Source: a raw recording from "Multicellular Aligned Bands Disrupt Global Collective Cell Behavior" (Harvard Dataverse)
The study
The authors confine primary pig aortic valve interstitial cells to 400 µm circular collagen islands microcontact-printed on ~20 kPa polyacrylamide gels and study their collective behaviour. Other experiments image islands daily, untreated or calcium-depleted with EDTA.

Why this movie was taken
It is one of several 24 h time-lapses of untreated islands, made to follow cells within single islands over time. Cell type is inferred from the paper. Grey is phase contrast; red is the authors' overlay, inferred to be propidium iodide (dead-cell nuclei), reportedly applied at the start. Red brightness is uncalibrated and changes across the whole experiment, so fading does not show recovery or clearance. Single panel, 50 frames, no printed clock or scale: about 30 min per frame (about 24.5 h) and about 1 µm per pixel are inferred. Culture age is unknown; no stimulus is recorded. The crop follows the island; any black margins lie outside the camera field. Abrupt whole-frame focus or shading changes are artefacts. Grey was divided by each frame's median, so overall brightness is not informative.

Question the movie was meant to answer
How do the cells' arrangement, shape and movement, and the red signal's positions, change or stay the same across the island over the recording?

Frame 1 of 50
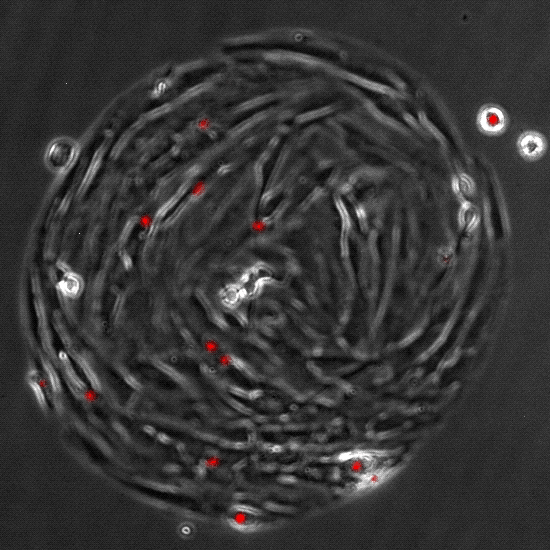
Valve interstitial cells, the fibroblast-like cells that maintain aortic valve matrix, have filled a collagen disc on a soft gel. Integrins should anchor them to the collagen, while actomyosin contraction pulls on the gel and neighbouring cells; the bare gel beyond offers little to grip. In other confined, spindle-shaped cell layers, such an edge turns cells parallel to it, and crowding passes that alignment inward. With no treatment recorded, the movie asks whether this organisation holds, flows or breaks down over a day, and where dead cells sit.

The island begins crowded and already patterned. Elongated cells wrap around most of the rim in concentric arcs, whereas inside, one group runs nearly straight across the arcs beside a less ordered centre. Orientation therefore changes between neighbouring domains, though one frame cannot show whether cells are circulating.

Roughly a dozen nuclei carry the presumed propidium iodide signal, meaning their membranes had failed. They are scattered through interior and rim, so death is not confined to one zone. The bright, rounded cells in the centre and at the rim lack clear signal and could be dividing, loosely attached or dying. Two rounded cells lie off the collagen, one labelled, consistent with poor attachment there.

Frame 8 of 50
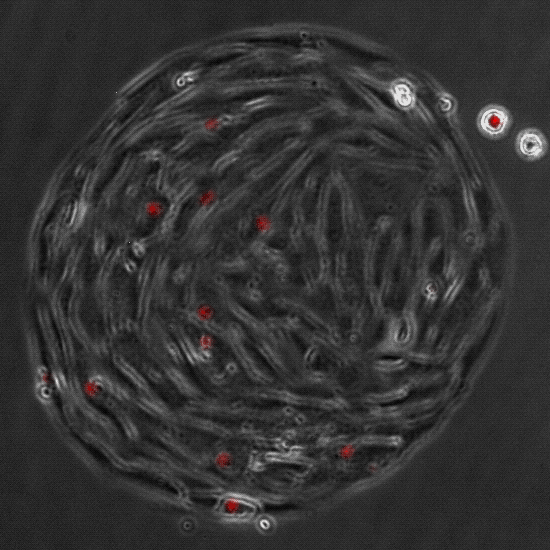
The living cells are probably still dividing and shuffling past one another over these roughly 3.5 hours, while the layer's overall pattern holds. In the lower interior, one cell rounds into a bright lens, becomes a two-lobed doublet within about half an hour, then flattens back among its neighbours. A rounded cell on the upper rim also becomes a doublet, and another doublet appears in the inner flank and largely respreads. This fits mitosis: cells loosen adhesions to round up, then daughters reattach. The central rounded cells seen first also spread, making death less likely for them.

Labelled nuclei shift unequally: the lower-central pair moves about 30–40 µm and spreads apart, while most others move under 20 µm and the labelled off-island cell barely moves. Dead cells are probably carried by crawling neighbours. Several drift clockwise, but one opposes this, so coherent rotation is unproven. Rim arcs and the straight inner domain persist, and no clear new labelled site appears.

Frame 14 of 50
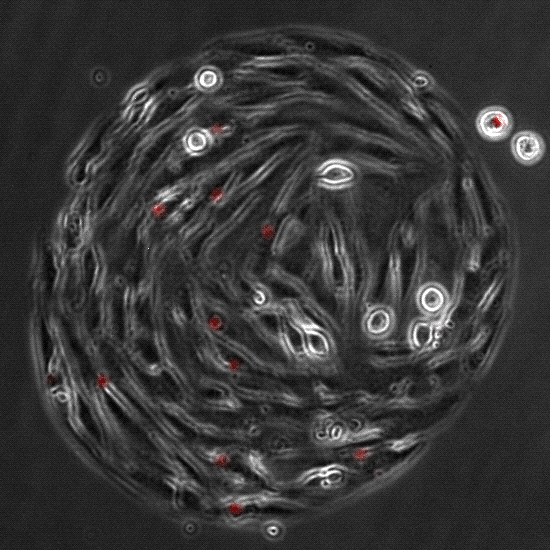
Cell rounding becomes more frequent and widespread over these roughly 3 hours, most likely because many cells are dividing. In the straight domain, a slender cell swells into a lens, becomes a two-lobed doublet lying along the domain's axis half an hour later, then narrows back into the stripe. Spindle-shaped cells often divide along their long axis, so daughters would inherit and preserve local alignment. Cells in the left flank also round and largely respread within about an hour. By now about half a dozen others are rounded, from upper rim to right interior; their outcome is unknown. The central cell that briefly became a three-lobed cluster left a small bright remnant, so blebbing or death is possible there. Absence of label on rounded cells is weak evidence if dye was given only initially.

Most of the same labelled nuclei remain detectable while the signal dims everywhere. The lower-central pair reverses: one moves about 35 µm counterclockwise and its partner about 15 µm the same way, undoing part of their earlier clockwise shift. Most others stay under 15 µm, weakening the earlier hint of rotation. Rim arcs and straight domain endure.

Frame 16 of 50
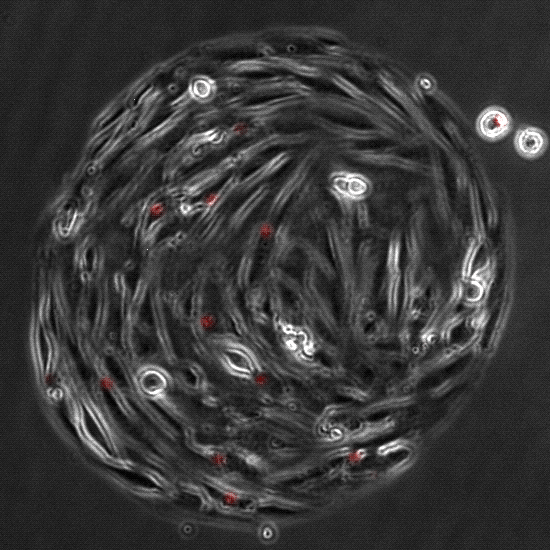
A cluster of right-interior cells completes a burst of rounding and division within this hour. Three neighbours were rounded; half an hour later two bright doublets stand there, one blebbing, and now the group has largely flattened into slender cells and small blebs. Crowding prevents matching every daughter to its mother. The upper-interior lens likewise pinches into two lobes joined by a narrow neck, probably cytokinesis; the lobes now sit closer together but are still bright. Its axis crosses the straight cells below, so division does not always follow that domain.

The lower-central pair becomes a granular, blebbing cluster. Daughters can bleb while reattaching, but early death is also possible. The upper-rim cell stays round throughout, leaving slow mitosis or weak attachment open. New rounding appears in the left flank and beside a labelled nucleus.

That labelled nucleus shifts about 30 µm and an upper one about 25 µm, both toward the right flank, while most move under 15 µm. Because one lies in the lower half and the other in the upper half, they travel in opposite senses around the disc, which suggests local transport, not rotation. No clear new label appears; arcs and straight domain hold.

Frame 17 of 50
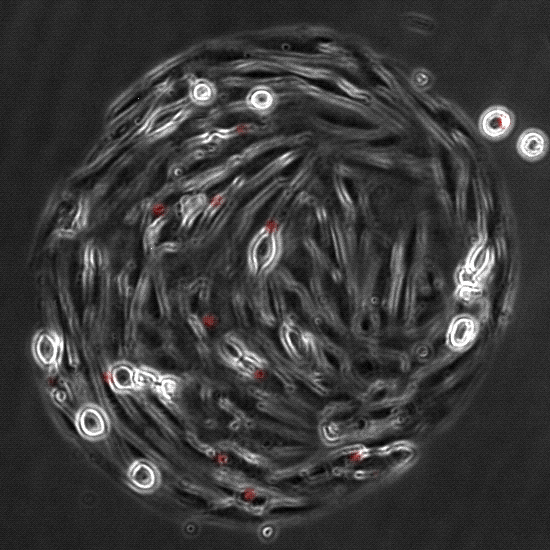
Division continues across the layer, and respreading daughters probably take their alignment from their neighbours. In this half hour the upper-interior doublet, which had pinched crosswise, disappears. At least one slender, bright cell now lies nearby along the straight domain, probably a daughter that turned as it reattached, so a crosswise division need not disrupt local order. The blebbing lower-central cluster has smoothed into elongated cells, making early death less likely. Beside it, the lens-shaped cell has become a two-lobed doublet along its long axis.

Rounding now becomes conspicuous along the left and lower-left rim, where three bulging spindle-shaped cells have become bright, rounded bodies, so rim cells probably enter mitosis too. Others round on the right flank, near the upper rim and, as a lens, beside a labelled nucleus. The left-flank round cell gives way to a row of lobes, perhaps blebbing daughters.

One lower-rim labelled nucleus moves about 20 µm along the arc; the rest move under 10 µm, with no clear new label. The overall pattern holds.

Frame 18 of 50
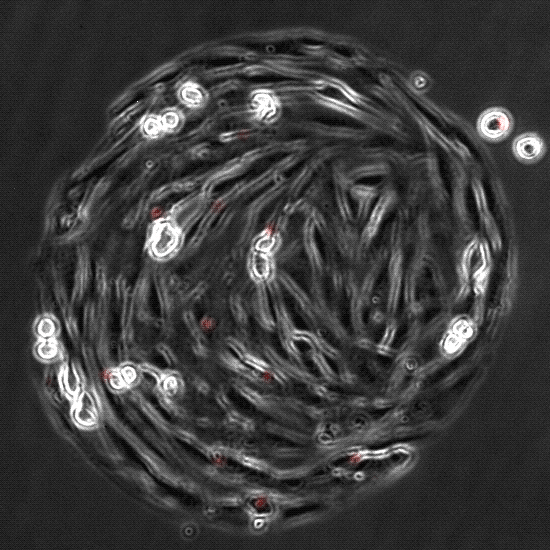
At least five cells now finish the rounding-to-doublet step in one half-hour, so mitosis explains most of this wave better than detachment or death does. At the left rim, on the right flank and in the upper-left spindle, daughters separate roughly along the arc. The central lens also splits lengthwise, keeping both daughters in the local alignment, probably because the mother's adhesions and neighbours set its spindle axis.

In the left-flank row, the lobe beside a labelled nucleus becomes a doublet, so that lobe was probably a separate mitotic cell and not a blebbing daughter. Below the left-rim doublet, a round cell is replaced by two elongated bodies end to end, probably daughters already respreading; the third rim cell is no longer visible, leaving respreading or loss open. The lower-central doublet has flattened into parallel slender cells. Another cell rounds beside the upper-left labelled nucleus, and the most recently rounded upper-rim cell is now blebbing, while the long-rounded one beside it stays compact.

One lower-rim labelled nucleus moves about 15 µm; the others move under 10 µm, with no clear new label.

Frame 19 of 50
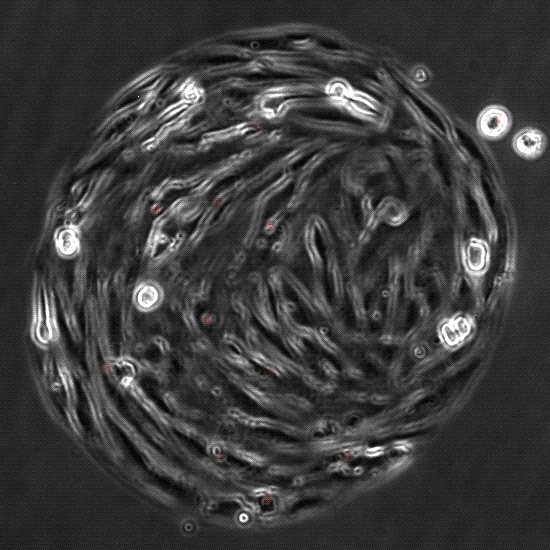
The division wave now moves into respreading: daughter cells rebuild adhesions and elongate within half an hour, mostly along the local alignment. The left-rim doublet gives way to a teardrop-shaped cell with long processes along the rim, and the end-to-end pair below it flattens into slender strands, which supports their being daughters. The upper-left doublet likewise becomes thin cells lying along the arc. The central doublet vanishes among its neighbours, leaving small blebs. The recently rounded, blebbing upper-rim cell elongates along the arc, so it was attached and viable; whether it divided is unclear. The neighbour that has stayed round for over two hours instead becomes a small, granular, blebbing body, so delayed mitosis and early death are both possible there.

New cells still enter the cycle of rounding. A right-flank spindle rounds up, a bright cell appears near the left rim, a swollen upper-right rim spindle becomes a bright, lobed body, and another round cell appears below the upper-left labelled nucleus. The large round cell beside that nucleus is replaced by a flat, angular cell with blebs, so it may have respread or moved to the new site.

Labelled nuclei stay nearly fixed except an upper one, which moves about 15–20 µm along the arc. No clear new label appears, and the arcs and straight domain persist.

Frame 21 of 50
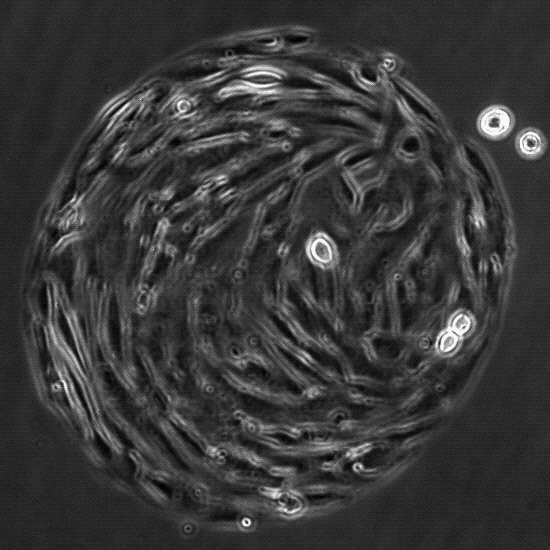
The burst of division subsides over this hour as rounded cells regain adhesions and elongate, leaving fewer rounded cells in the layer. The round left-flank cell first draws out into a teardrop, then becomes a thin spindle; bright upper-rim and right-flank cells likewise merge into the local arcs. Several show no doublet, so division between frames and simple respreading both remain possible. The upper-rim cell that had stayed round longest shrinks to a small ring-like body, which leaves early death open for it. The remaining right-flank doublet goes from pressed-together lobes to two distinct bodies roughly along the arc, fitting late cytokinesis. They stay rounded for at least half an hour, slower to respread than some earlier daughters.

Mitotic entry probably continues at a lower rate: the slender central cell broadens, then rounds into a bright oval.

The propidium iodide signal fades everywhere and is now undetectable, even off the island. That shows no clearance of dead cells, but nuclei can no longer be tracked. Before fading, most moved little; one lower-rim nucleus shifted about 10–15 µm along the arc. Arcs and straight domain persist.

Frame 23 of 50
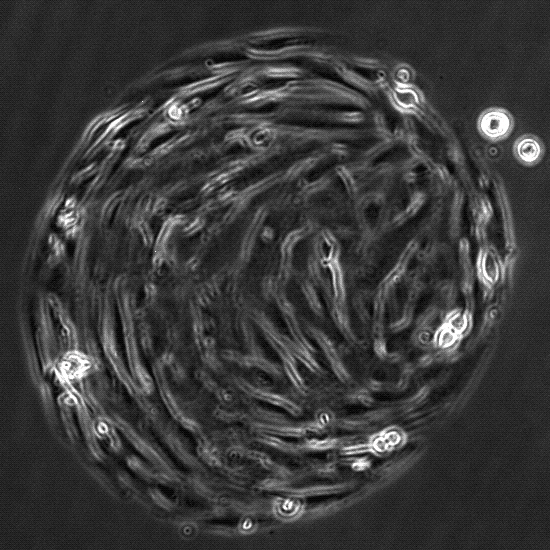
Division picks up again rather than winding down, so the lull I described at frame 21 was brief. The central oval cell becomes a two-lobed doublet along its long axis within half an hour; another half hour later, slender cells stand there, confirming rapid division and respreading. In the upper rim, a swollen spindle likewise becomes a bright, lobed body, then vanishes into the arc, probably as respread daughters.

A left-rim cell rounds, then turns into a blebbing cluster, fitting late cytokinesis, though early death is possible. Along the lower-right rim, a doublet appears beside an elongated cell without a round stage being caught, suggesting rounding and cleavage can fit within one interval. New lens-shaped cells at the upper-right and right rim are probably entering mitosis.

The right-flank daughters are only now losing their sharp outlines, over an hour after separating, so readhesion time varies widely. Propidium iodide remains undetectable. The rim arcs absorb these divisions, while cells crossing the straight domain's right end bend and rearrange.

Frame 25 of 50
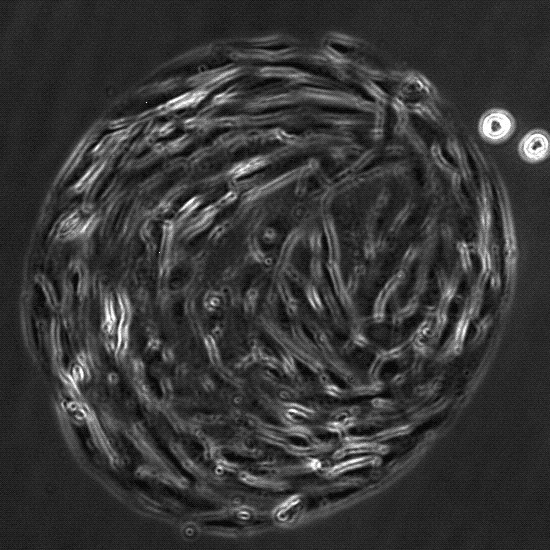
The layer passes another set of mitotic cells back into its arcs over this hour. The right-rim lens cell pinches into two lobes, then slender cells lie there along the rim, confirming the division I suspected. In the left flank, a large round cell appears among spindles and gives way half an hour later to two bright, parallel spindles, probably its daughters. Both lie along the local arc, so neighbours and regained adhesions probably guide their elongation.

The lower-right rim doublet has flattened within half an hour, whereas the right-flank pair first stretches side by side, then thins. The left-rim cluster shrinks to thin strands and small lobes, favouring late cytokinesis over death. The upper-right lens cell instead breaks into lobes and becomes a granular, low body: respreading or early death.

Toward the right interior, thin cell processes now border darker patches. These may be very flat cells or small gaps; phase contrast cannot decide. Rim arcs and the straight domain persist, and propidium iodide remains undetectable.

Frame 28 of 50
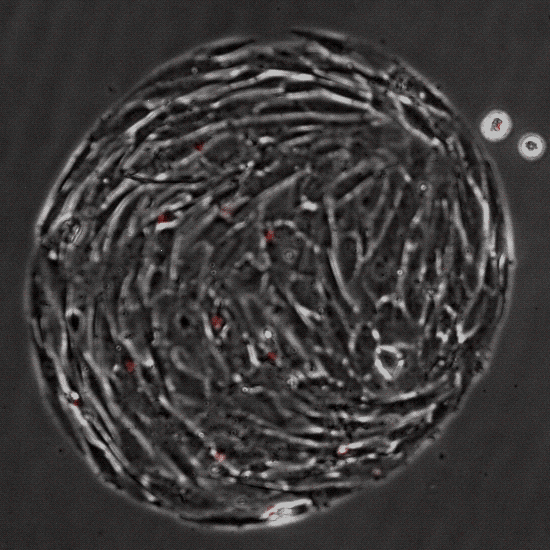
Dead cells have mostly stayed in the layer rather than being cleared: propidium iodide is detectable again at about a dozen scattered sites, most of them within about 15 µm of where a labelled nucleus was last seen. The signal returns abruptly, as an imaging change, not as new death. One upper nucleus reappears about 50 µm counterclockwise of its last position, so it was either carried there or its identity is mistaken. Neighbouring cells still carry nuclei unequally. Over the last hour the lower-rim nucleus moves about 20 µm along the arc and a left-flank one about 15 µm, partly inward, while most move under 10 µm in mixed directions, so local transport still fits better than rotation.

Division probably slows, as I see no clear new doublet. The left-flank daughters thin into the arc, and a bright, swollen lower-rim cell stays thick, leaving mitosis or weak attachment open. The upper-right granular body persists unlabelled, making prompt respreading less likely and early death still possible.

In the last half-hour, the cells crossing the upper-right arcs almost at right angles lose that arrangement, probably by turning or retracting. A bright-edged patch stands out in the right interior, either a gap or a flat cell. Arcs and straight domain persist.

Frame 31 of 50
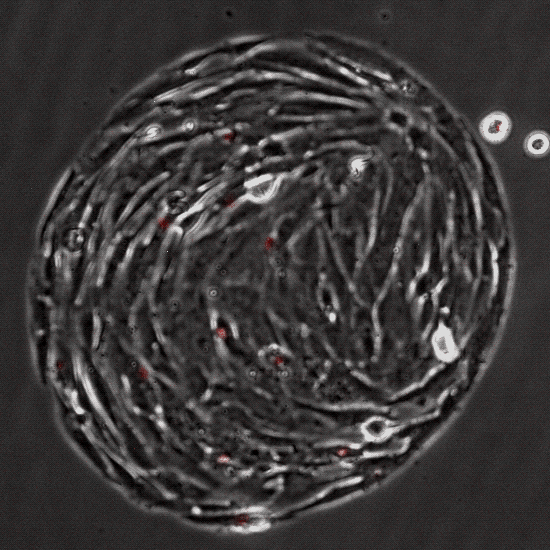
Mitosis resumes over this hour and a half, so the slowdown at frame 28 was only another lull. In the right interior, a bright oval cell appears, then gives way to a smaller body with a chain of blebs, then slender remnants, fitting division and respreading. The upper-right arc cell likewise rounds, becomes an elongated, lobed body and flattens. The bright-edged patch I left open was probably a cell: a granular, bright body fills its site, then flattens. On the right flank, a swollen spindle rounds up, another cell rounds near the lower-right rim, and others bulge or round in the upper-left and upper-right interior, probably entering mitosis.

Dead nuclei now reveal clockwise streaming along parts of the rim. The left-rim, lower-rim and upper nuclei move about 30–40 µm that way, the lower-rim one with its thick neighbour. Two lower-right nuclei barely move and most inner ones shift under 20 µm, two on the left drifting the opposite way, so cells are probably sliding along the arcs locally; whole-island rotation remains unsupported. Arcs and straight domain persist.

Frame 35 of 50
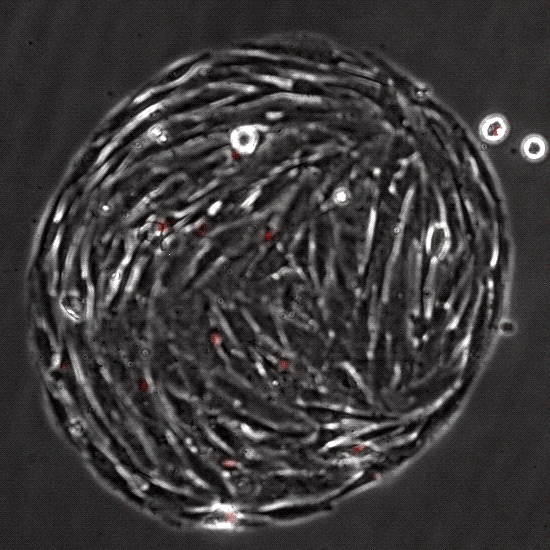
Three of the suspected mitoses now resolve. The rounded lower-right cell becomes a doublet within half an hour, then flattens into slender cells half an hour later. The swollen upper-left interior cell likewise splits into two lobes lying end to end along the local spindles, then flattens, so this division also kept to the local axis. The right-flank oval cell gives way to elongated bodies that merge into the arc, probably respread daughters. Beside a labelled nucleus in the same upper-left group, a bright, lobed body appears within half an hour and thins out over the next hour, perhaps another division. The upper-right cell stays compact and round while moving about 35 µm, suggesting weak attachment or early death. Division probably continues: in the last half-hour a cell rounds beside the upper labelled nucleus, and a right-flank spindle swells.

The clockwise rim streaming does not persist. The lower-rim nucleus moves about 35 µm clockwise, then backtracks roughly two thirds of that distance, and the left-rim nucleus goes about 15 µm clockwise and returns. A lower-right one drifts the opposite way. One inner nucleus moves about 40 µm along the diagonal spindles of the upper-left interior. Cells therefore probably shuttle along aligned tracks, with alignment setting the axis rather than the direction. No clear new label appears, and the arcs and straight domain persist.

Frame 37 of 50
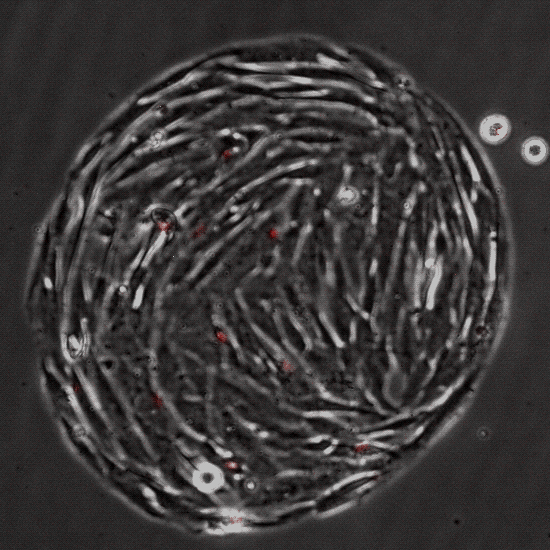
Cell division continues as cells on the left side slide along their arcs. The swollen right-flank spindle becomes a bright, lobed body within half an hour, then slender cells lying end to end along the arc, fitting lengthwise division and rapid respreading. The rounded cell beside the upper labelled nucleus collapses into small lobes around a darker centre, probably respreading daughters, although no clear doublet was caught. In the lower interior, a large round cell appears within the last half-hour where only elongated cells lay, probably a new mitotic entry.

On the left, a compact granular body and two labelled nuclei shift counterclockwise, the body by about 45 µm and the nuclei by 20–25 µm; other nuclei barely move. The body carries no label but keeps its rounded, granular outline as it travels, so it is more likely a dying cell or debris carried by neighbours than a crawling cell. The reversal of the earlier rim streaming supports shuttling over rotation. Nearby, spindles give way to a low-contrast patch, either flat cells or a gap. The compact upper-right cell develops an irregular outline but remains unresolved. Arcs and straight domain persist, with no clear new label.

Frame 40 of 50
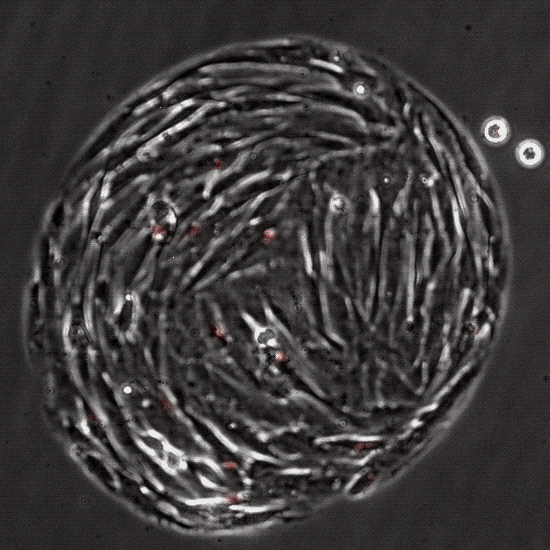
Cells in the lower half keep dividing and respreading, while movement concentrates along the left rim. The large round lower-interior cell becomes blebbing lobes within half an hour, then a compact block, and finally a lobed body and a teardrop drawn out along the arc. This fits daughters reattaching, though no clean doublet was caught. Beside a central labelled nucleus, a spindle thickens and then swells into a lobed body still holding its long processes, so mitosis is likely but unproven. The right-flank daughters flatten, whereas the granular left-flank body dims but stays compact.

The outermost cells now loosen in two places. On the left rim the end of an outer strand draws away from the cells above it and slides about 50 µm counterclockwise, leaving a small step in the border. One left-rim labelled nucleus travels about 35 µm the same way, continuing the earlier drift, so cells there probably share a local track; most other nuclei move under 15 µm. At the lower-right rim, an outer cell's end pulls back and bulges beyond the border. The compact upper-right cell shrinks and turns granular, now favouring early death.

Cells along the left rim and flank now border dark ovals, either small gaps or very flat cells. Rim arcs and the straight domain persist.

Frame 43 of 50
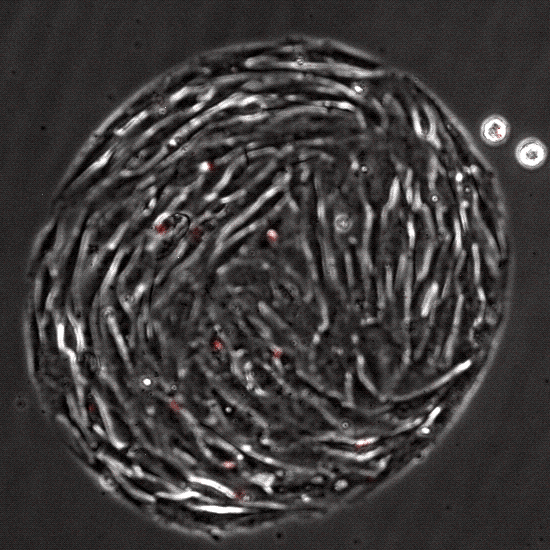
Cells finish the suspected divisions and tighten back into the arcs over this hour and a half. The swollen central cell beside a labelled nucleus is gone within half an hour, leaving short, slender bodies along the same axis. These are probably respread daughters, though no doublet was caught. The lower-left lobed body and teardrop flatten equally fast. On the lower-right rim, a cell briefly becomes a bright, lobed body and flattens half an hour later, so mitosis probably continues at a low rate.

Elongated cells now lie where most of the dark ovals stood along the left rim and flank, so any gaps among them were transient. The bulging lower-right strand also settles back into the border, but a shallow step remains at the left rim, where the outer strand's end moves on by only about 20 µm.

The left-rim labelled nucleus stops its counterclockwise drift and edges back about 10 µm; others move under 15 µm, again favouring shuttling. The compact upper-right body persists as a faint ring, still suggesting early death.

Near the straight domain's right end, the cells crossing toward the rim lose their clear line, so that boundary is rearranging while the domain itself holds.

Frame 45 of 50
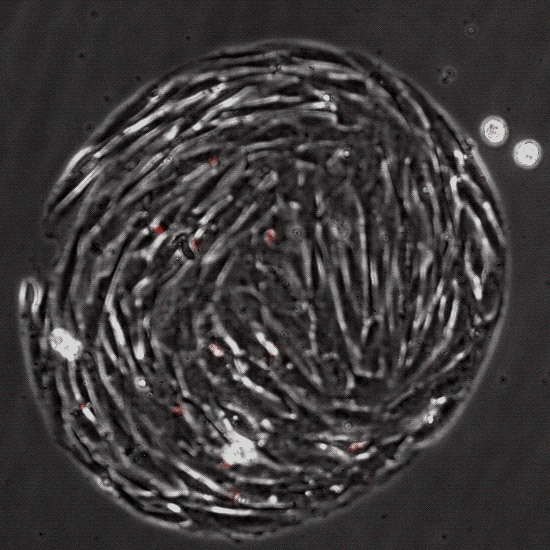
The step in the left rim widens into a notch roughly 30 µm deep, because the outermost strand keeps parting from the cells above it. Its end slides about 55 µm farther counterclockwise within this hour, and in the last half-hour it curls and bulges off the island, while thick, bright cells border the other side. The strand's end has been moving this way along the rim since about frame 38, so progressive sliding or retraction explains the notch better than a sudden break; contractile tension or a weak grip on the collagen edge could both contribute.

Below the notch, an elongated cell has rounded within half an hour, then becomes a larger two-lobed body, fitting mitosis. Rounding may have loosened the rim further, but that is only a timing link, and the step came first. A lower-interior cell also rounds beside a labelled nucleus, then turns irregular and lobed: division or early death. On the upper right flank a cell swells into a bright body and flattens within half an hour, perhaps a quick division.

Labelled nuclei move about 10 µm or less, with no clear new label, so the disruption remains local. Most arcs and the inner domains persist.

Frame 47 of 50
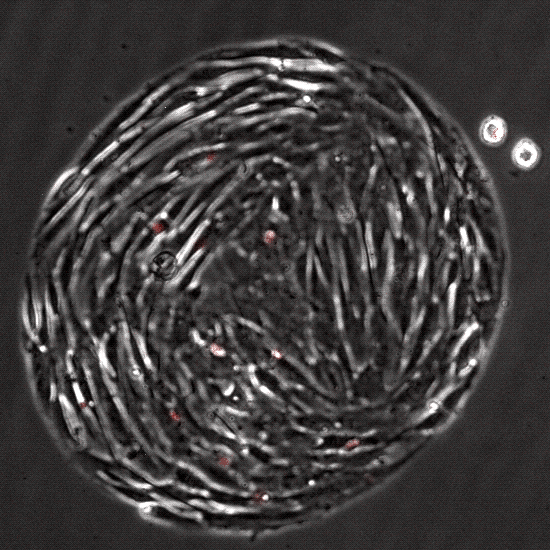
The rim cells repair the left-side notch within an hour, so the local loss of contact at frame 45 was reversible. In the first half-hour the curled strand straightens against the island although a gap remains; elongated cells then line the border again. They probably slid along the collagen edge and re-formed contacts, helped by respreading: the two-lobed body just below has become slender cells along the rim, supporting mitosis.

In the lower interior, the irregular cell disappears within half an hour, leaving a crescent-shaped body. A large round cell appears about 45 µm toward the centre, then gives way to small bright lobes and short cells. Rapid division with respreading is likely. At this short distance the round cell may be the first cell displaced, though detachment or death cannot be excluded.

One lower-rim labelled nucleus moves about 25 µm counterclockwise while most stay nearly fixed, again suggesting local shuttling. A low-contrast central patch stands out, either flat cells or a gap; arcs and straight domain persist, with no clear new label.

